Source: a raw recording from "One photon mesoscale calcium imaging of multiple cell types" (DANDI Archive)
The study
The collection holds one-photon widefield calcium imaging of mouse dorsal cortex with GCaMP6 in one neuron class: excitatory, or PV, SOM or VIP inhibitory interneurons. Mice with labelled excitatory neurons were imaged awake and anaesthetized, interneuron lines awake, so that cortex-wide activity can be compared across brain states and cell types.

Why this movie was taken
It is one recording of many, not chosen for its content: mouse SLC07, anaesthetized, GCaMP6 in excitatory neurons, no stimulus or behaviour recorded. Both hemispheres are seen from above, front at the top. Left: fluorescence at 470 nm excitation, vessels dark. Right: 470 nm dF/F minus 395 nm (reference) dF/F, each against the pixel's median in this clip, from -3.8% (black) to +5.5% (white); brighter means more calcium. Signals are pooled; single cells are not resolved. Each wavelength was taken at 10 Hz; three raw frames are averaged per movie frame (0.3 s), 200 frames, 0 to 59.7 s, an excerpt of a longer run. The right panel is smoothed, with dim and saturated pixels damped; no motion or bleaching correction. Vessel-shaped changes and flicker outside the brain are residual blood or movement signals. Scale not reliably recorded; the view may be mirrored.

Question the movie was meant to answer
How does pooled excitatory-neuron calcium vary over space and time across the dorsal cortex under anaesthesia, and how do the two hemispheres compare?

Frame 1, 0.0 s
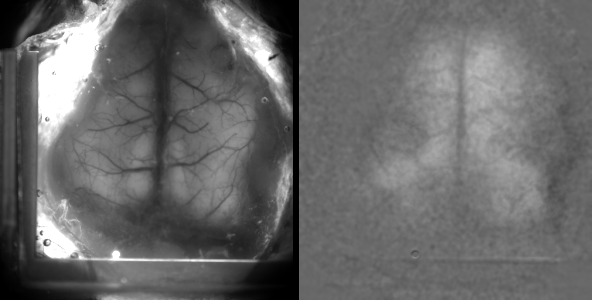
The dorsal cortex of an anaesthetized mouse is active at the start of this excerpt: its excitatory neurons carry modestly raised calcium across much of both hemispheres. GCaMP6 in these cells brightens when spikes and synaptic input let calcium in, so each pixel pools many cell bodies, dendrites and axons, weighted toward the upper layers. Pial veins drain into the sagittal sinus between the hemispheres; blood there absorbs light, so the dark midline strip is not silent cortex. Frontal motor areas lie anteriorly, somatosensory areas laterally, and retrosplenial and visual areas posteriorly.

In other work, anaesthetized cortical networks alternate between depolarized, firing up states and quiet down states, which spread through local and long-range connections, while callosal axons and shared thalamic input help couple the hemispheres. With no stimulus, this recording probes such spontaneous activity and its bilateral symmetry.

Calcium is above each pixel's median in frontal and medial cortex and in a band running back and outward through posterior cortex, probably including visual areas, while lateral, probably somatosensory, cortex stays near its median. The pattern is broadly mirrored, but the posterior signal reaches farther back in one hemisphere. A single frame cannot tell whether this activity is rising, fading or travelling.

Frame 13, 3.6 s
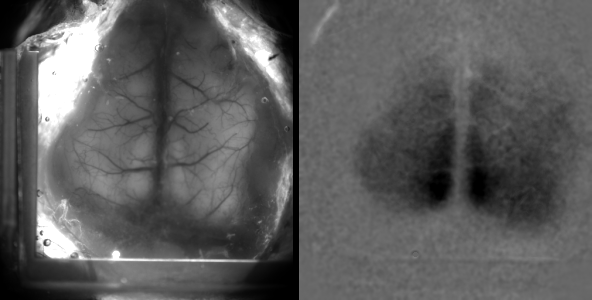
The excitatory network passes from widespread activity into a synchronized quiet state, probably an up-to-down transition. Calcium fluctuates modestly at first, then by 1.8 s climbs in frontal and posterolateral cortex of both hemispheres. It appears to peak cortex-wide near 2.4 s, though bright rims along vessels and a streak outside the brain show movement then, so that peak's height is unreliable.

The fall begins by 3.0 s in paired posteromedial patches, probably retrosplenial cortex, while frontal and some posterolateral areas remain raised. By 3.6 s the drop has spread forward and outward across most of both hemispheres, deepest where it began; the most anterior cortex stays near its median. Neurons probably stop firing together as recurrent excitation fails, and calcium is then cleared. The bilateral match fits callosal or shared subcortical coupling. The loss fills tissue rather than tracing vessels, favouring calcium, although residual blood or movement signals may contribute.

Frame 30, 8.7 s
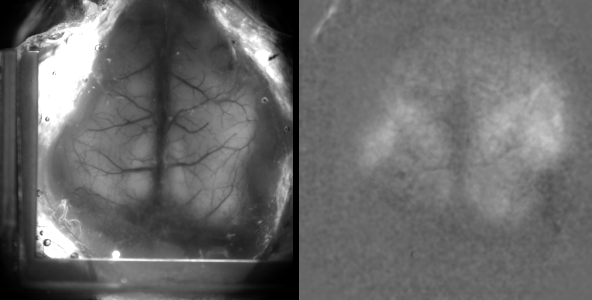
The anaesthetized cortex falls quiet repeatedly, with brief posterior bursts of excitatory activity between the lows, before most of it reactivates. Posterior calcium recovers in part by 4.2 s, in retrosplenial cortex on both sides and probable visual cortex of one hemisphere, but from 4.5 to 5.4 s both hemispheres are low again. At 5.7 s four posterior patches become active, a medial pair in probable retrosplenial cortex and a lateral pair in probable visual cortex, while more anterior cortex stays low. This is probably a local up state whose recurrent excitation did not recruit the rest of the network. Retrosplenial cortex drops out first, by 6.3 s, leaving a visual focus that is stronger in one hemisphere; by 6.6 s those neurons are quiet too, and the retrosplenial pair is among the deepest lows.

The quiet state then lasts through 8.4 s, almost 2 s. A faint brightening along one lateral margin follows vessels, so it does not show where recovery begins. Within 0.3 s, by 8.7 s, much of both hemispheres is active, most strongly lateral, probably somatosensory, cortex, though the two sides differ in strength and posterior extent. The changing sites argue against one fixed initiation site, while the paired patches again fit callosal or shared thalamic coupling.

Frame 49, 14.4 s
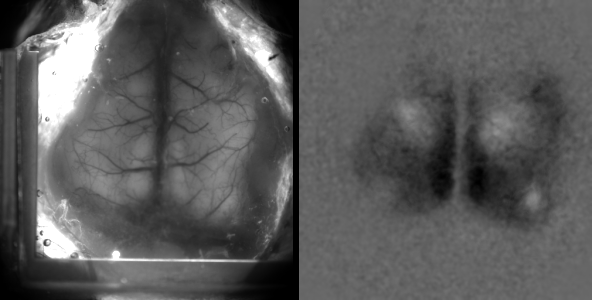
The excitatory network breaks into territories that fall quiet at different times, instead of switching as one. The 8.7 s burst grows into a broad rise at 9.0 s, strongest in anterolateral cortex of one hemisphere, but bright vessel rims and the streak outside the brain show movement then, so its height is unreliable. By 9.9 s calcium has dropped in mirrored bands, probably somatosensory and adjoining motor cortex, while retrosplenial cortex stays near or slightly above its median. The balance reverses briefly at 11.7 s, when paired retrosplenial lows lie between raised central and posterolateral areas, returns by 12.3 s, and reverses again at 13.5 s. By 14.4 s the retrosplenial fall is deep and spreads laterally, sparing paired central patches, probably somatosensory, and one posterolateral focus with no clear partner across the midline.

Local recurrent excitation probably sustains those islands briefly while their neighbours enter a down state; interhemispheric coupling aligns the larger patches but evidently not every focus. The sagittal sinus stays much nearer its median than the retrosplenial lows beside it, favouring a tissue signal over a venous one. Anterolateral cortex of one hemisphere stays raised from 9.6 to 12.6 s, but its streaked core may include vessel or movement signal.

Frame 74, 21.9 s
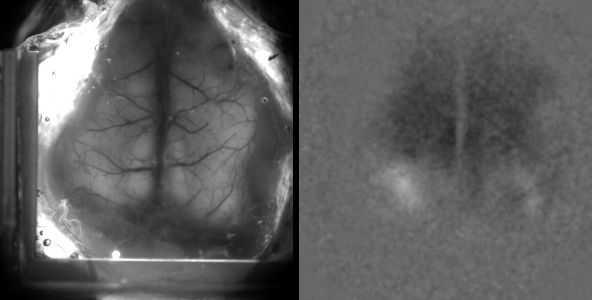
The excitatory network recovers through its central cortex into an active period broken by short lows, then collapses almost everywhere before visual cortex restarts. The drop seen at 14.4 s deepens to a cortex-wide low at 14.7 s. By 15.0 s mirrored central patches, probably somatosensory and motor, are active again while retrosplenial cortex is still low, and retrosplenial calcium is back near its median by 15.6 s. A further widespread low at 16.2 s interrupts this recovery; central cortex is then raised at most moments from 16.8 to 19.8 s, perhaps as several merged bursts, while anterolateral cortex of one hemisphere is usually low.

The active period ends at 20.1 to 20.4 s, when retrosplenial, visual and lateral cortex fall together rather than in a simple inward sequence. Retrosplenial cortex recovers for a moment at 20.7 s, but by 21.3 s nearly all cortex is deeply low. At 21.9 s frontal and central areas remain low, and posterolateral, probably visual, cortex is active on both sides. It is stronger in the hemisphere opposite the lone 14.4 s focus, so that earlier imbalance was probably a momentary network state, not a lasting difference in labelling or optical access. Callosal or shared thalamic drive probably recruits both visual areas, with local excitability setting each side's strength.

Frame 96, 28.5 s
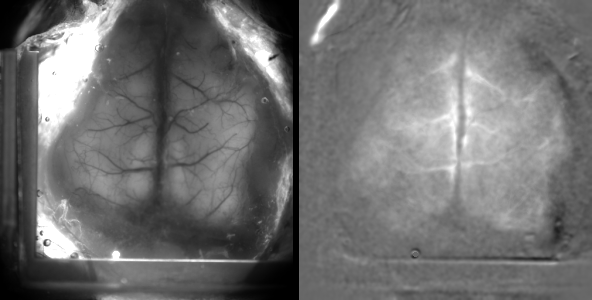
The excitatory network repeats a cycle of posterior bursts and wider silence while frontal cortex stays mostly quiet. Retrosplenial cortex rises on both sides at 22.2 s as visual activity shrinks to one focus, then falls with most of the cortex by 22.8 s. At 23.1 s retrosplenial and visual areas fire together; by 23.4 s retrosplenial cortex is low while small lateral foci appear, and from 23.7 to 24.3 s calcium is low almost everywhere, deepest in the retrosplenial pair. Retrosplenial cortex leads the recovery at 24.9 s. At 25.5 s it is active with visual and lateral, probably somatosensory, areas on both sides, yet no deep low follows. At 26.4 s retrosplenial cortex is active largely alone, and by 27.3 s a deep widespread low returns.

The burst-then-low order also occurred at 5.7 to 6.6 s, so adaptation currents, synaptic depression or inhibition may contribute, but the 25.5 s burst shows that silencing is not automatic. The close mirror pairing again fits callosal or shared thalamic drive.

By 28.5 s both hemispheres appear raised, but bright vessel rims and cover-edge changes show movement, as at 2.4 s; a widespread up state is plausible, but its strength and pattern are unreliable.

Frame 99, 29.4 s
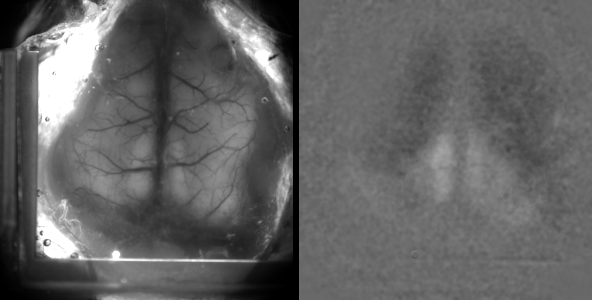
The excitatory network goes from a broad, movement-contaminated rise to a posterior burst, while frontal and central cortex fall quiet. Calcium appears raised across both hemispheres at 28.8 s, least in paired retrosplenial patches, and is near its median almost everywhere by 29.1 s. Vessel rims fade over the same 0.3 s, so movement ending probably accounts for part of that drop, and its speed should not be read as calcium clearance.

By 29.4 s the pattern is tissue-shaped and easier to trust: frontal, motor and probable somatosensory areas are low on both sides, while retrosplenial cortex is raised on both. In one hemisphere the retrosplenial signal is stronger; in the other it is weaker but continues outward into probable visual cortex, which was low there at 29.1 s. Retrosplenial neurons therefore again run out of step with anterior cortex, as at 26.4 s, probably through their own recurrent or thalamic drive. Callosal coupling may pair the two sides without equalizing their spread.

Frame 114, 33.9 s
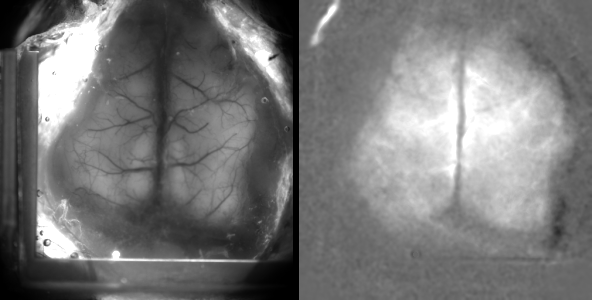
The excitatory network runs through posterior-weighted bursts, each followed by quieting, then a cortex-wide rise. A retrosplenial and visual burst at 29.7 s gives way by 30.0 s to lows in retrosplenial and central cortex on both sides, while a lateral, probably somatosensory, focus is active in one hemisphere only. At 30.9 s retrosplenial and probable visual pairs are active under quiet anterior cortex, repeating the 6.0 s pattern; by 31.5 s nearly all cortex is low, deepest in posterior retrosplenial cortex. At 32.1 to 32.4 s retrosplenial and visual areas return, with the same lateral focus by 32.4 s, sparing mirrored central patches, and by 33.0 s calcium is again low nearly everywhere. Recurring patterns suggest that stable circuits favour certain activity combinations, with callosal coupling pairing some areas but not the lateral focus.

By 33.9 s both hemispheres are strongly raised, most along medial central cortex. Neurons that have probably recovered from adaptation may be recruited together in a global up state, but vessel margins that darken at 33.6 s and brighten at 33.9 s, with the streak outside the brain, show movement, so the height is unreliable.

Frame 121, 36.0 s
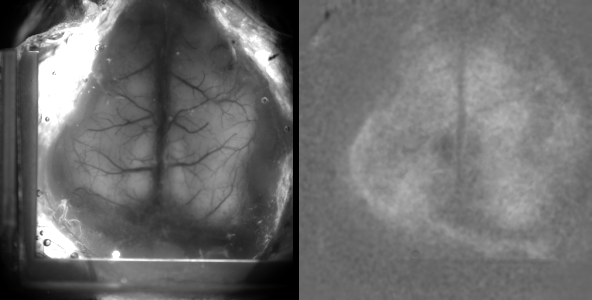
The excitatory network stays active after the global rise, but posterior cortex splits: probable visual areas remain strongly active while retrosplenial cortex lags behind them. Calcium falls toward moderate levels by 34.5 s, although fading bright rims along the sagittal sinus make movement part of that drop. Paired posterolateral foci, probably visual cortex, emerge at 34.8 s, and at 35.1 to 35.4 s a second broad rise includes central cortex and is weakest in posterior retrosplenial cortex. Vessel rims and the streak outside the brain return then, so its height is uncertain.

At 35.7 s the visual pair, near 3% above median, remains clear around retrosplenial cortex at about 1%, with a central, probably somatosensory, focus stronger in one hemisphere. By 36.0 s these areas are fading, and a small dip toward the median appears beside the midline in more anterior retrosplenial cortex, clearer on one side. Visual and retrosplenial neurons, which rose together at 30.9 s, are therefore not locked together. Local recurrent or thalamic drive probably sustains the visual pair, while callosal coupling helps align its two sides.

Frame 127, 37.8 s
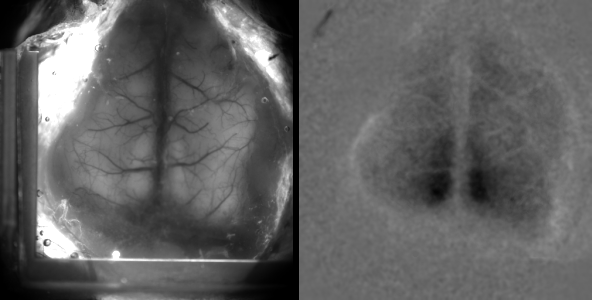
The excitatory network goes through a posterior silence and then a wider one about 1.2 s later, with a brief, patchy burst between them. The midline dip at 36.0 s proves to be the start of retrosplenial silencing: by 36.3 s it forms paired low strips, and by 36.6 s it is deepest posteriorly and reaches probable visual cortex, farther in one hemisphere, while frontal and central cortex stay at or above their median. In that hemisphere a lateral, probably somatosensory, focus is already active without a partner, resembling those at 30.0 and 32.4 s.

By 36.9 s activity is widespread and includes retrosplenial cortex, but the visual area that was low on the focus side is still patchily low while its counterpart is raised. This suggests the focus may help initiate the up state, while some neurons remain refractory. Central cortex quiets by 37.2 s while medial and visual cortex stay raised, then retrosplenial cortex falls by 37.5 s, leaving a small posterolateral island that is gone by 37.8 s. Vessels stand out near their median against the darker tissue, favouring lost neuronal calcium.

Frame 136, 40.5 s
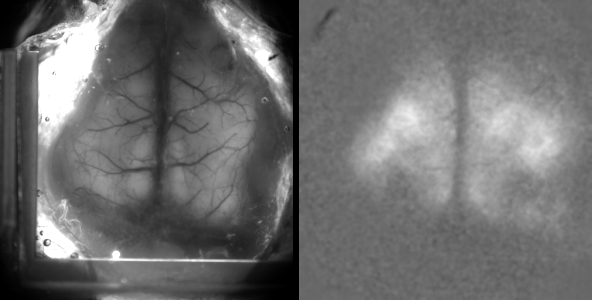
The excitatory network goes from a posterior burst into a deep down state, then reactivates mainly through central and lateral cortex. By 38.4 s calcium has recovered broadly, with a probable visual focus in one hemisphere; by 38.7 s paired retrosplenial areas join it while central cortex falls. Only small posterolateral foci stay raised at 39.0 s, one on each side, and from 39.3 s retrosplenial cortex is deeply low, with both hemispheres low by 39.6 s. A retrosplenial burst again precedes a deep local low, which adaptation or synaptic depression could explain, although loss of shared drive is possible because the rest of the cortex falls too.

By 40.2 s paired, probably somatosensory, areas are active along with the same one-sided visual focus, while retrosplenial cortex is only near its median. By 40.5 s the somatosensory pair is stronger and retrosplenial cortex has joined, as that visual focus fades. Recruitment probably spreads medially through corticocortical links, though later recovery of retrosplenial neurons could give the same order. The sinus stays near its median without bright vessel rims, making this bilateral up state more trustworthy than the 33.9 s rise.

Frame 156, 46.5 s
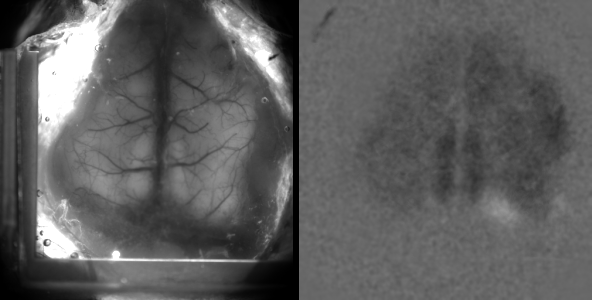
The excitatory network holds a long active period in which retrosplenial cortex repeatedly drops out on its own, then most of the cortex quiets. Calcium is broadly raised at 41.4 s, with an intense, probably visual, focus much stronger in one hemisphere. At 42.0 s paired posterior retrosplenial areas are low while frontal and anterolateral cortex stay active; the same pair is low again at 43.2 s between raised lateral areas. At 43.5 s central and visual areas are strongly active on both sides, with retrosplenial cortex weaker. By 44.4 s that balance has reversed, with retrosplenial cortex raised and visual areas at or below median. This alternation shows they can be recruited separately, probably through distinct recurrent or thalamic inputs.

Visual and retrosplenial cortex fire strongly together at 45.0 to 45.3 s, fade at 45.6 s and return at 45.9 to 46.2 s. By 46.5 s nearly all cortex is modestly low, most in the retrosplenial pair and along one lateral margin, while the sinus stays nearer its median, favouring lost neuronal calcium. A small focus close to the 41.4 s site remains, without a partner. Local excitability there probably exceeds what callosal input can transmit to the other side.

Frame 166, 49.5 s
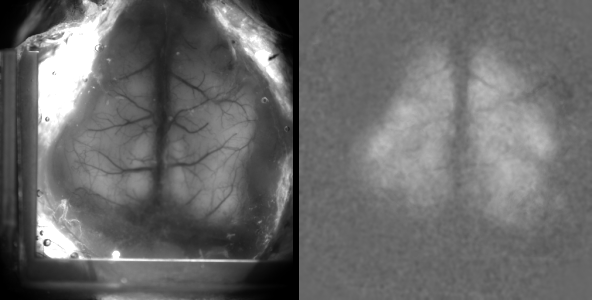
The excitatory network passes from one quiet spell through a brief sequence of territories into a deeper down state, and only then into widespread activity. By 47.1 s paired anterolateral, probably motor and somatosensory, and posterolateral, probably visual, foci are active around quiet central and anterior retrosplenial cortex. They weaken by 47.4 s; at 47.7 s central and retrosplenial cortex are active on both sides while lateral margins are low, and by 48.0 s retrosplenial cortex has fallen, leaving a strong mirrored central, probably somatosensory, pair nearly alone. By 48.3 s that pair has faded into a cortex-wide low, deepest in retrosplenial cortex. The pair is thus the last island of a failing burst, like the central islands at 14.4 s; its neurons probably form a tightly recurrent unit, coupled by callosal or thalamic input, that outlasts its neighbours.

At 48.6 s activity returns, mainly medial and posterior. At 48.9 s an intense band joins probable visual and lateral somatosensory cortex in the hemisphere of the 46.5 s focus, with a weaker lateral partner opposite, suggesting coupling shares timing better than strength. By 49.5 s both hemispheres are raised and more even. The sinus stays near its median without bright rims, favouring a genuine global up state.

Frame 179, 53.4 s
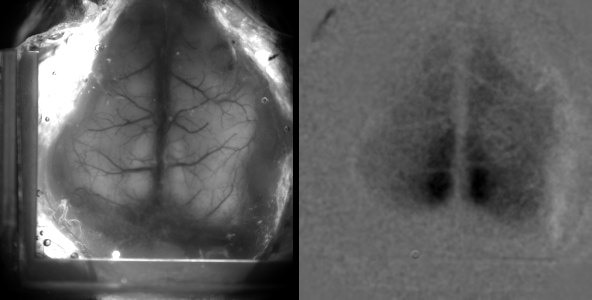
The excitatory network leaves its global up state through a posterior silence and then a wider one about 1.2 s later, separated by a brief posterior and midline reactivation. By 50.1 s activity is concentrated in medial, central and probable visual cortex; the broad rise at 50.7 to 51.0 s coincides with vessel rims and a streak outside the brain, so its height is unreliable, but posterior retrosplenial cortex visibly lags. Visual and central neurons are still active at 51.6 s, mostly in one hemisphere, and by 51.9 s only one visual focus stays clearly raised as retrosplenial cortex falls.

By 52.2 s retrosplenial calcium is deeply low on both sides, while central cortex is near its median with an active, probably somatosensory, island in one hemisphere. Retrosplenial cortex has recovered by 52.5 s; by 52.8 s mirrored central and lateral areas are low, and visual activity favours the hemisphere opposite the 51.9 s focus, again suggesting momentary differences in excitability. At 53.4 s nearly all cortex is quiet, deepest in the retrosplenial pair, with the sinus nearer its median.

Retrosplenial cortex was raised before both lows, so local adaptation remains possible, but movement hides how strong it was before the first; lost thalamic or cortical drive may contribute.

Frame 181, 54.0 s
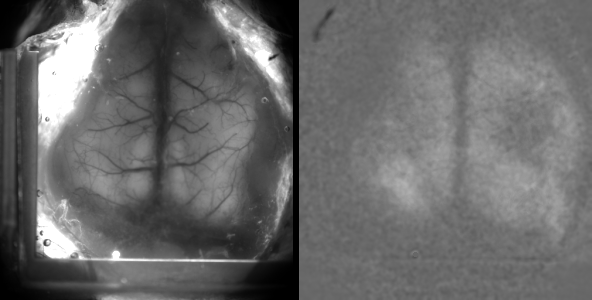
The excitatory network leaves its down state from front to back, then most of the cortex becomes active together. By 53.7 s frontal and central calcium has climbed part of the way to the median, slightly above it along the anterolateral edge of one hemisphere, while the paired retrosplenial lows persist and the drop deepens a little in probable visual cortex. Posterior neurons are therefore still quiet as anterior ones begin to recover.

By 54.0 s both hemispheres are raised, including much of the retrosplenial cortex that was deeply low 0.3 s earlier. The jump fits either a rapid cortical wave or recruitment by long-range cortical or thalamic input: in isoflurane-anaesthetized rats, bursts start at a focus and cross the whole cortex, typically within 0.1 s [PMC7835516], faster than this movie can follow. Visual activity is a compact focus in one hemisphere but broader in the other, where a lateral, probably somatosensory, patch is less active without a clear partner. Coupling again shares timing better than pattern. The sinus stays near its median without bright rims, favouring a genuine up state.

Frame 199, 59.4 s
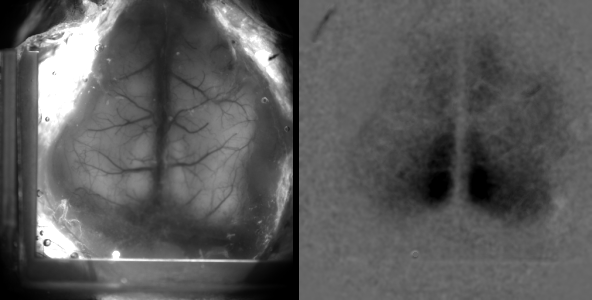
The excitatory network passes from a posterior burst through a posterior silence into a long active period, then ends in a cortex-wide down state. Retrosplenial cortex is strongly active on both sides at 54.6 s; at 54.9 s probable visual cortex is active on both sides and retrosplenial cortex mainly on one, while frontal and central areas are low. By 55.2 to 55.5 s the retrosplenial pair is deeply low, with the rest of the cortex only mildly so, and by 55.8 s it is recovering. This burst is therefore followed by strong local silencing, consistent with adaptation or lost drive.

Both hemispheres are raised from 56.4 to 58.5 s, apart from a short interruption at 57.9 s, when posterior cortex is low and a lateral focus stays active in one hemisphere. Visual foci also favour one side, most clearly at 57.3 s. By 59.1 s the retrosplenial pair is low again, and by 59.4 s calcium has collapsed cortex-wide, deepest in that pair, while the sinus stays nearer its median, favouring lost neuronal calcium. Adaptation accumulated over sustained firing, or withdrawn thalamic drive, probably ends the up state. Callosal or shared input again aligns the shutdown better than local foci.

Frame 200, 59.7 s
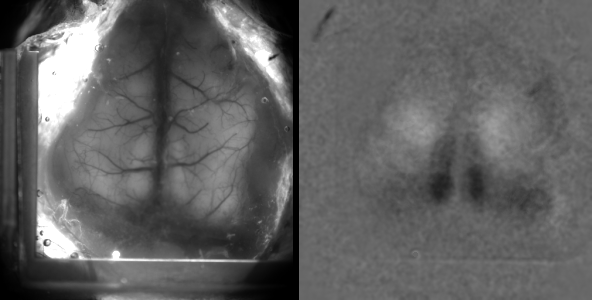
The excitatory network begins to leave its deep down state through a mirrored central pair, probably somatosensory cortex, while posterior neurons remain quiet. Within 0.3 s calcium in these patches goes from below to above its median on both sides, and frontal cortex returns close to median. Retrosplenial cortex is still the lowest, though less so than at 59.4 s, and probable visual cortex stays low, slightly more in one hemisphere.

Paired central cortex also led at 15.0 and 40.2 s, so its neurons sometimes regain excitability early or receive strong thalamic drive, with callosal or shared input aligning the two sides. It does not lead every recovery: retrosplenial cortex rose first at 24.9 s. The patches fill tissue without bright vessel rims, favouring calcium over movement.

The excerpt ends before any wider recruitment. Over the minute, the hemispheres share the timing of large transitions better than the strength or extent of local activity.

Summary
Excitatory neurons of the anaesthetized dorsal cortex alternate between shared active and quiet periods, probably up and down states sustained by recurrent excitation and ended by adaptation, synaptic depression, inhibition or lost thalamic drive. The movie shows pooled calcium; these mechanisms are inferred. Quiet states covered most cortex at 3.6, 4.5 to 5.4, 6.6 to 8.4, 14.7, 21.3, 23.7 to 24.3, 27.3, 31.5, 33.0, 39.6, 48.3, 53.4 and 59.4 s, usually deepest in paired, probably retrosplenial, areas. Most were brief; the longest lasted about 2 s.

Between them, neurons were recruited by territory. Posterior bursts engaged retrosplenial and probable visual areas at 5.7, 23.1 and 30.9 s under quiet anterior cortex. Mirrored central, probably somatosensory, pairs led recoveries at 15.0, 40.2 and 59.7 s, and outlasted their neighbours at 14.4 and 48.0 s. Retrosplenial cortex could also drop out alone while other areas stayed active (42.0, 43.2 s). Widespread activity at 40.5 to 41.7, 49.5, 54.0 and 56.7 s lacked bright vessel rims and is the most trustworthy; rises near 2.4, 9.0, 28.5, 33.9, 35.4 and 50.7 s carried movement signals. The last frame catches central cortex reactivating while posterior cortex remains low, so the next state is unknown.

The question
The movie answers it partly. Excitatory calcium varies over tenths of seconds to seconds, sometimes across nearly all dorsal cortex (49.5, 59.4 s) and sometimes in separate territories (21.9, 48.0, 59.7 s). The hemispheres share the timing of large transitions and often mirrored patterns, but differ in local strength and extent. Outside movement and after the cortex-wide signal is removed, the two sides still correlate closely in retrosplenial (0.96), frontal (0.91) and central (0.83) cortex, but weakly in visual cortex (0.35). Other widefield work in mice likewise found bilateral fluctuations strongest near the midline and weaker in monocular visual cortex [PMC6510533]. Callosal or shared thalamic input could explain the pairing; neither was tested.

Area names are inferred from position. Values are relative to each pixel's median, the baseline is higher in the last third of the clip, and the deepest retrosplenial lows reach the display floor, so amplitudes and the length of late active periods are uncertain; movement and residual blood add to this. Frames 0.3 s apart cannot resolve fast spread. An awake clip with the same subject id fluctuated less (standard deviation of mean cortical signal 0.5% against 1.2%), but one clip per state cannot establish what differs in wakefulness, and other cell types were not compared.

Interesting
1. Retrosplenial cortex often falls deepest, several times soon after its own burst (6.6, 39.3, 55.5 s), but the link is weak: 12 of 19 clear peaks outside movement were followed by a deep low within 1.2 s, against 54% of all moments. Its neurons may adapt strongly or lose shared drive. The recurring low is fairly certain, the cause uncertain. Burst-triggered averages over the longer run, with local electrophysiology and thalamic silencing, would test this.

2. Mirrored central cortex led recovery at 15.0, 40.2 and 59.7 s, although others began in retrosplenial or visual cortex (5.7, 24.9 s) or nearly everywhere at once (8.7, 54.0 s). These neurons may sometimes regain excitability early. I am moderately confident in the pattern, less in the cause. Atlas registration, onset-latency maps and callosal or thalamic silencing could separate these inputs.

3. Posterolateral foci favour one hemisphere, and the favoured side changes (14.4, 21.9 s). Momentary local excitability may set strength while shared input sets timing. Imbalance is clear; its origin is a guess. Motion-corrected bilateral correlations over longer recordings, with paired electrodes, would show whether side preference is random or persistent.

